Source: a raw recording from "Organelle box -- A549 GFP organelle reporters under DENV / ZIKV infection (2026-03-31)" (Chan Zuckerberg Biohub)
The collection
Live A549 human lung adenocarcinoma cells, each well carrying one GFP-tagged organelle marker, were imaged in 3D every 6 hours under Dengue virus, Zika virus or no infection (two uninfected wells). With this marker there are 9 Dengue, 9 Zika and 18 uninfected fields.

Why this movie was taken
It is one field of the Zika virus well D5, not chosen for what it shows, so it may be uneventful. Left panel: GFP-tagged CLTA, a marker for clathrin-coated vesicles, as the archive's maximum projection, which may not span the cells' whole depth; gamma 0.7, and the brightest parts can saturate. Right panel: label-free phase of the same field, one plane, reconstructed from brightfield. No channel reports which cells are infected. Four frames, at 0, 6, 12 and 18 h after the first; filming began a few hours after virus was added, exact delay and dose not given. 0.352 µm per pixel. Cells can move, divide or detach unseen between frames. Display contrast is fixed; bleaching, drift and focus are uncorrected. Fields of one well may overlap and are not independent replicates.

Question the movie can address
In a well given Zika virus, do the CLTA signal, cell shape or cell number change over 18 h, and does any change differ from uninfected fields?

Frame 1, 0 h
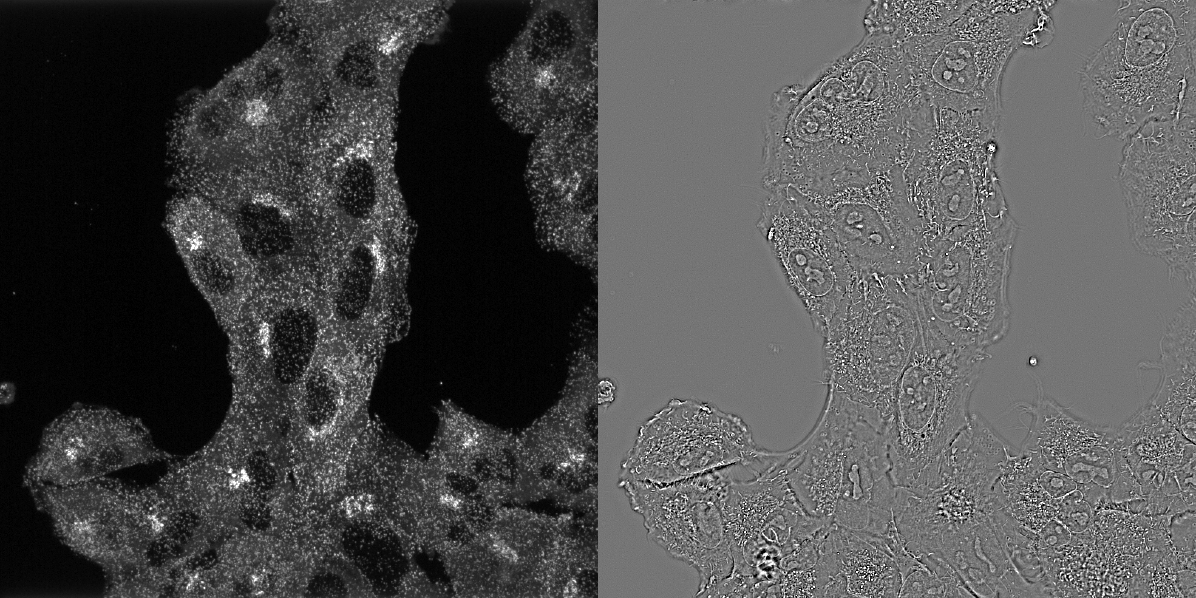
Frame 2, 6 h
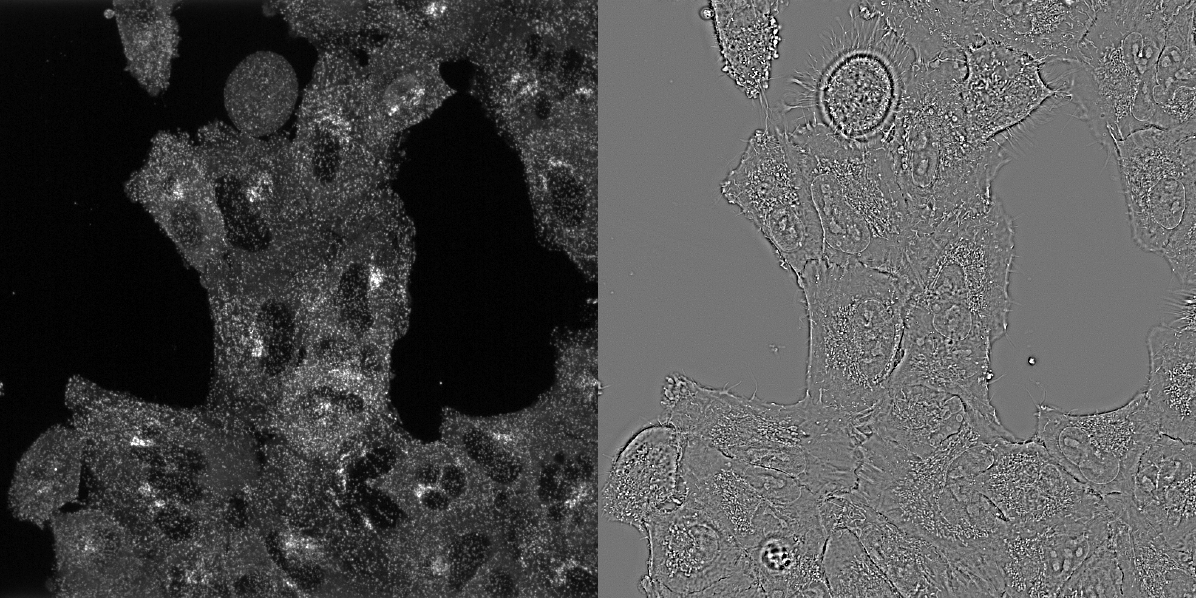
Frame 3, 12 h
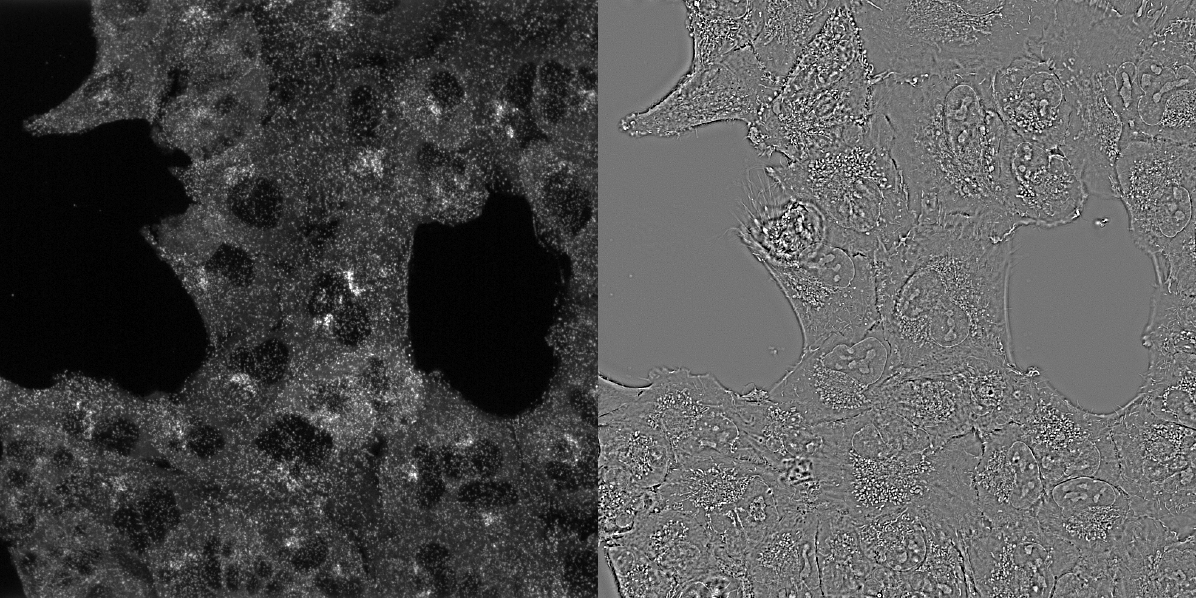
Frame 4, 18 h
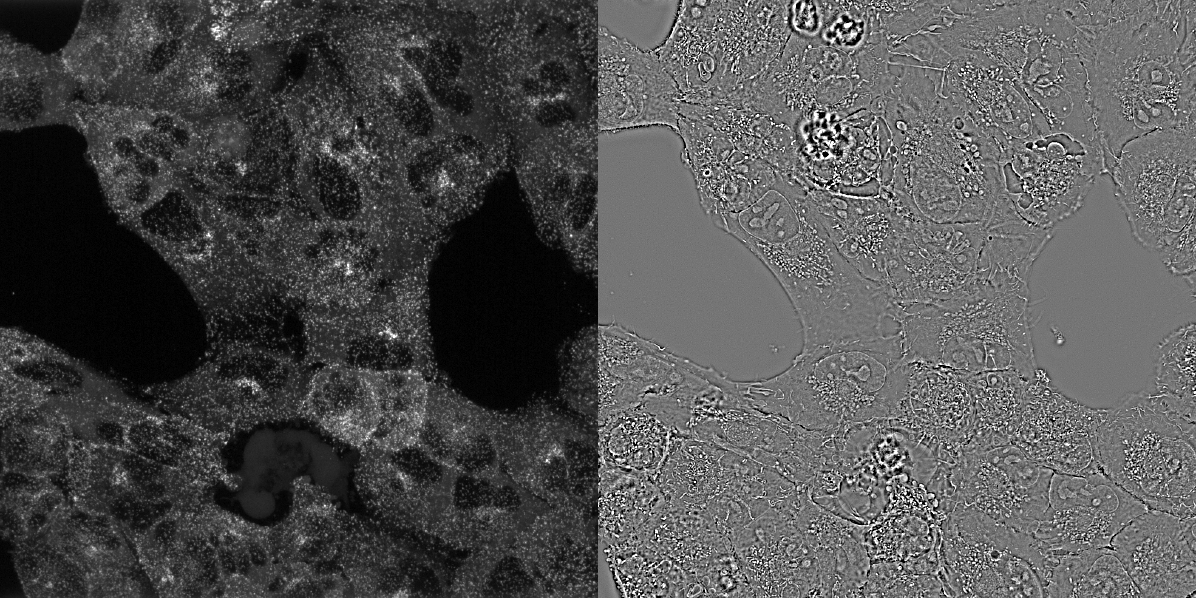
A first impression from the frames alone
Ballooned remnant keeps a CLTA haze after losing its puncta. In the frames, a lobed body shows even CLTA haze about as strong as that of living neighbours but no puncta. In phase its lobes look smooth and clear around a refractile granular core. The cell was not in this state 6 h earlier. Classical apoptosis usually shrinks and fragments a cell, so clear balloons with collapsed contents fit swelling or late membrane blistering better (inference). Retained haze suggests that coats came apart before the soluble protein leaked out, or that fixed or autofluorescent protein remains. Another field of this Zika well reportedly holds a branching remnant, so the death form may vary.

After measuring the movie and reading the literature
Dead cell keeps diffuse clathrin, loses its spots
In one field of a well given Zika virus, one apparently dead cell in the last frame had smooth swellings filled with an even clathrin-reporter glow but almost no clathrin spots; three other remnants, one of them in a Dengue well, were only partly poor in spots, so this is best read as ordinary late cell death seen clearly once.

What cannot be tested comes first: no channel reports death, membrane integrity, autofluorescence or infection, and frames are 6 h apart. The claim kept is narrow. One body in six movies shows even clathrin-reporter haze with nearly no dots.

Clathrin normally appears in these cells as bright dots, the coated pits and vesicles, over a dim haze of unassembled protein. At 18 h one body in the lower sheet breaks that pattern: smooth lobes around a coarse, refractile core, with a dark rim around much of it. Six hours earlier spread, dotted cells covered the place; which of them died cannot be told.

Lobe haze is 64-66 on a 0-1000 scale against 2.5 in empty ground, and matches neighbours' haze at the 5th to 25th local percentiles. Dots number 4 in 5,339 pixels, 0.7 per 1000, against about 20 in neighbours; artificial dots of neighbour brightness placed in the lobes were always found. The projection could hide which slice the haze comes from and can add overlying signal, but it cannot easily remove dots, since a maximum keeps the brightest; dots outside its depth would be lost. Matching lobe outlines in the single-plane phase image argue that the haze belongs to the body.

The measurement that went against breadth is this: three other remnants, two Zika and one Dengue, keep 10-12 dots per 1000 pixels, half of normal, and one is hardly depleted by a relative threshold. Two uninfected fields have no whole-cell remnant, but do have small dim fragments that could not be measured cleanly. With one well per virus, no link to Zika can be drawn.

The best explanation is late death with blistering. Blisters fill with cytosol and so carry unassembled reporter, while organelles collapse into the core. The core lacks dots too, so something beyond exclusion from blisters, such as coat loss or degraded signal, is probably also at work. That coats fell apart before protein leaked is possible but untested. The core is dimmer than the lobes, which argues against autofluorescent debris without excluding it. Swelling is local only; the rim says the footprint shrank.

The record has no paper. The nearest opened paper shows dead macrophages keeping ballooned membranes and their protein; delayed loss of large proteins in secondary necrosis is also known, as is blebbing of Zika-infected A549 cells. What is left as new is one picture of clathrin light chain in such a body. Four searches found no equivalent, which does not prove absence. A death dye, an empty channel and minute-scale frames would settle it.

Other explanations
(a) Primary lytic death with ballooning (necrosis, pyroptosis-like) instead of post-apoptotic blistering: about 15%; clear balloons fit; no dye separates them. (b) Autofluorescence or fixed, trapped protein giving most of the haze: about 12%; not excludable without an empty channel. Against: dim core, and haze differing about 2-fold between remnants (53 here, 64, 112, 141), though debris of varied thickness could also vary. (c) Overlying or underlying cell or out-of-focus light: about 3%; outlines match phase, edges are sharp, moat is dark. (d) A Zika-specific death form: not supported; the full form is one cell, and the weaker form also occurs in the Dengue well.

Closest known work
Nearest opened: PMC9754625: pyroptotic macrophages keep a ballooned membrane with little LDH release when NINJ1 is blocked, though already dead. Same: balloons that hold contents after death. Differs: macrophages, pyroptosis, membrane dye, no clathrin. Left as new: only the picture of clathrin light chain in such a body, n = 1. Others: PMC10657445 (opened): NINJ1 loss reduces LDH release but not dye entry in secondary necrosis, and swelling triggers NINJ1 oligomers; fibroblasts, no organelle marker. PMC12401683 (opened): apoptotic bodies are stable for hours, then release content; no clathrin. PMC12697764 (opened): blebbing and shrinkage, then secondary necrosis, in HeLa. PMC7349056 (opened): Zika-infected A549 cells show shrinkage and blebbing at 4 days in an experiment on RIG-I knockouts, with wild type largely protected. PMC11166935 (opened): label-free imaging of SARS-CoV-2 infected cells to death; no clathrin. PMC7508361 (abstract only): caspase-independent death of Zika-infected myoblasts. Searches for clathrin coats in dying cells returned nothing on the subject.

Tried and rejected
Chance punctum-free patch: rejected by 2,000 random discs. Missed puncta: rejected for ordinary brightness by injection. Overlying cell: disfavoured by matching outlines. Against the reading: a disc reaching the lobe edge gave 7.9 puncta per 1000 px; the other remnants are only half depleted, and ZIKV_6 barely so by the relative threshold; P25 haze is below the ring median and P5 above it; the body shrank in footprint rather than swelling. The DENV_2 f2 mask touches neighbouring cells, so its punctum count is probably too high. Fragments in DENV_2 and uninf2_5 at 0 and 6 h could not be measured: masks ran into punctate neighbours and a check discs were badly centred. By eye, the uninfected fragments also show dim haze, so punctum-poor debris as such is not limited to infected wells. Rounded cells keep puncta (21.6 per 1000 in main frame 2, 22.4 in uninf1_5), so rounding alone does not do it. The low-texture detector also flags living lamellae and was not used as a count. The left-gap background disc in a check included cells and was discarded. Coarse-phase area at 18 h was larger in Zika fields (24,000-36,000 px) than Dengue (8,600) or uninfected (500-700), but with one Zika well, one Dengue field and possible focus effects, no virus effect is claimed.

